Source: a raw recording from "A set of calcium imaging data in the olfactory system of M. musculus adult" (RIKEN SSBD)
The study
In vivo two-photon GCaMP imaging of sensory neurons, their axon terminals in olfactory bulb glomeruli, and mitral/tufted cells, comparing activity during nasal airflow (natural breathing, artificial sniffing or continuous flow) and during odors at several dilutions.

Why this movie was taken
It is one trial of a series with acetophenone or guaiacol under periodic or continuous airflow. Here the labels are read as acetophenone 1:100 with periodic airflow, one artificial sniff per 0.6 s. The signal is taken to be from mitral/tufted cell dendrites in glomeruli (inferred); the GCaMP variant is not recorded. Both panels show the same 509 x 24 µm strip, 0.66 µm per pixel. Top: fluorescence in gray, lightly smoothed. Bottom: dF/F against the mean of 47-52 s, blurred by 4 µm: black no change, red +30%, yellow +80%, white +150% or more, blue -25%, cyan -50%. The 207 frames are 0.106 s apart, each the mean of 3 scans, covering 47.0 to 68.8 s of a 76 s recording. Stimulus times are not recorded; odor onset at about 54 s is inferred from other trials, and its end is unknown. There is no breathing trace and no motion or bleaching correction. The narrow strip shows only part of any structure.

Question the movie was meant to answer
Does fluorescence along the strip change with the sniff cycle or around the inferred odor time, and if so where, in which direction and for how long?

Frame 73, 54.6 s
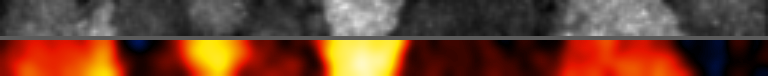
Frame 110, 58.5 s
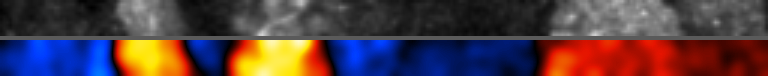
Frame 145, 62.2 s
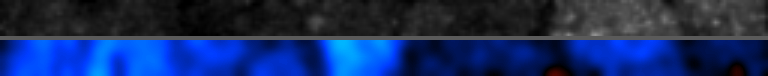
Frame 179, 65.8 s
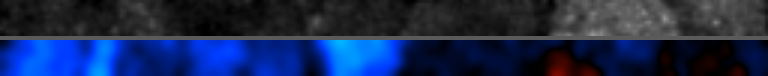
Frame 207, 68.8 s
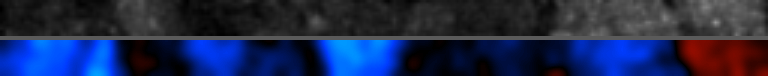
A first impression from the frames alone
First-volley latency seems to predict the rest of the response: early glomeruli adapt and stay suppressed, late ones follow sniffs or recover first. Seen: at 54.6 s the mid-strip glomerulus, the small glomerulus and the narrow band are already strongly raised. The patch nearer the far end, the territory next to the mid-strip glomerulus and the neighbour beyond the brightest glomerulus are still near baseline, though raised by 55.0 s. The early group falls below baseline by about 56-57 s and stays low to 68.8 s. The first two late territories pulse until about 60.4 s. The patch nearer the far end and the neighbour are back at baseline by the end. The territory next to the mid-strip glomerulus recovers less, and the brightest and far-end glomeruli are intermediate in latency, so the ordering is imperfect. Known: higher effective odor concentration shortens latency and increases receptor adaptation. Inference: one variable, effective receptor affinity for acetophenone, could set latency, adaptation and recovery time. The notes describe these three separately and do not link them.

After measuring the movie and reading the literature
Early smell responders fade, but timing predicts imperfectly
In one strip of mouse olfactory bulb, the three patches that light up first to acetophenone fade within about two to four seconds and stay dim in all four recordings, but two of those three keep following the sniffs for another odor, so being early does not by itself decide what a patch does next.

The deciding test, an acetophenone dilution series at full scan rate over more glomeruli and animals, could not be run. What follows is from one strip and six movies; cause is untested.

Seen: with acetophenone 1:100, in 4 of 4 movies, the three earliest territories (mid-strip, small, band) lose sniff-locked output and go below baseline at 56.2-58.6 s, while the two latest (patch, nextmid) pulse until about 61 s. The two intermediate territories split: far-end collapses, the brightest follows. So the first reader's grouping is real.

Prediction by latency is looser. The whole spread, except the neighbour, is about one frame. Over seven glomeruli, latency does not significantly predict late sniff-following (rho 0.39-0.57). It does predict final level with continuous airflow or all trials pooled (0.82, p 0.032), not in the periodic repeats (0.68, p 0.11), where first-peak size does better. Far-end is slightly later than the brightest glomerulus by normalised latency in 4 of 4 trials yet collapses, but the 12-16 ms gap is within fit error and reverses in 2 of 4 with a fixed threshold.

Guaiacol is the useful contrast. In 2 of 2 movies the same territories are again first, and 3 of 4 now follow sniffs; the band still fades. Their half-rise is 21-70 ms later on the sniff clock, as affinity would predict, but different odor arrival would do the same. Against affinity as sole cause, latency within guaiacol predicts nothing, and the small glomerulus has similar first peaks for both odors and opposite fates.

Recovery separates too. The brightest glomerulus ends near baseline with periodic airflow (-0.16, -0.08) but at about -0.55 with continuous airflow. The neighbour's late volley is absent with continuous airflow, so it is not simply a low-affinity response.

Could processing produce this? Averaging three scans makes latency differences below 106 ms model-dependent, and gray saturation (up to 9%, or 20% in guaiacol mid) distorts peaks. Offset was not subtracted, so dF/F peak and undershoot share a denominator. The excerpt stops at 68.8 s, hiding later recovery. None of these makes one territory collapse beside another that pulses in the same frames.

Best reading, about 50%: odor-specific strong drive then adaptation, site inferred. Nearest opened paper, PMC8059884, already shows adapting versus following glomeruli that depend on odor and concentration; PMC4672005 links early spike responses to stronger adaptation. Left as new is the joint ranking with recovery and airflow mode. The probable source paper could not be read.

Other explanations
1. One variable, receptor affinity, sets latency, adaptation and recovery. For: acetophenone grouping 4 of 4 movies; pooled latency vs end rho 0.81 (p 0.001; 0.70, p 0.025 without edge). Against: pooled latency vs late amplitude 0.50 (p 0.08; 0.44, p 0.17 without edge), guaiacol, and the airflow effect on recovery. 15%.
2. Response strength rather than latency. For: first peak vs end -0.79 vs latency 0.68 in Per. Against: latency is better in Con (0.82 vs -0.64) and over all four (0.82 vs -0.64); small glomerulus has similar peaks and opposite fates; nextmid has a large peak and keeps following. Peak and undershoot share a resting-fluorescence denominator. 10%.
3. Circuit inhibition. For: gap and neighbour are suppressed during odor. Against: 3 of 4 collapsing territories follow guaiacol sniffs; published glutamate imaging finds suppression largely in the input (PMC8059884). But blocking postsynaptic excitation reduced adaptation in that lab's later study (PMC8578712). 15%.
4. Odor delivery: the 21-70 ms later guaiacol rise may come from vapor pressure, sorption or valve timing. Not excluded; it would remove the within-glomerulus support.
5. Processing artefact (bleaching, saturation, motion, averaging): under 5% for the grouping, but it could produce the fine latency ranks.

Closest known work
NEAREST: PMC8059884 (opened, passages read): glutamate onto mitral/tufted dendrites; higher concentration turns sniff-following into adapting responses and lowers inhalation coherence; the most sensitive glomerulus adapts more; the same glomerulus can be coupled to breathing for one odor and not another. This already covers the adapting/following split and its odor dependence. Left as new: only ranking first-sniff latency against later fate and recovery in the same glomeruli, plus the effect of airflow mode on recovery.
PMC4672005 (opened, passages): early and late excitatory mitral/tufted responses (not the sharp subset) differ in adaptation (latency change 11.5 vs 2.6 ms; amplitude 25.6 vs 11.4 Hz). Closest latency-adaptation link; spikes, not glomeruli; no recovery.
PMC12236928 (opened, passages): affinity-ordered glomerular onset, earlier is larger; within a sniff, not across sniffs.
PMC4585128 (opened, passages): habituation after 30 s odor is peripheral; no latency link seen.
PMC8578712 (opened, passages): postsynaptic blockade reduces adaptation of glutamate input for many pairs.
PMC6397951 (opened, passages): glomerulus-specific onset latencies; no adaptation link seen.
PMC7198493 (opened, passages): sensory neurons lacking OMP fall silent after a burst; analogue only.
PMC7378796 (opened, passages): sniff-locking; cites Iwata 2017.
PMC6666444 (Lecoq 2009): could not be opened.

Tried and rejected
Latency as a rank predictor of late sniff-following over 7 glomeruli: not significant in any acetophenone set (rho 0.39-0.57, p 0.19-0.39). Latency vs end level: significant in Con and all-trial sets (0.82, p 0.032), not in Per (0.68, p 0.11; half-rise 0.64, p 0.14). Column bins: not independent; latency-end 0.60-0.72 and 0.43-0.67 after removing peak in acetophenone, supporting a link, but latency-late amplitude only 0.08-0.38 after removing peak, and about zero or negative for guaiacol late amplitude. Neighbour as a late odor responder: rejected, no volley with continuous airflow (peak 0.03-0.11). Half-rise fits stopped on an error before the last weak guaiacol ROI; 13 pairs used; Con movies have no sniff clock and were not fitted. Recovery to within -0.2: often not reached in the window. Far-end/brightest as a firm inversion: downgraded to a tie.

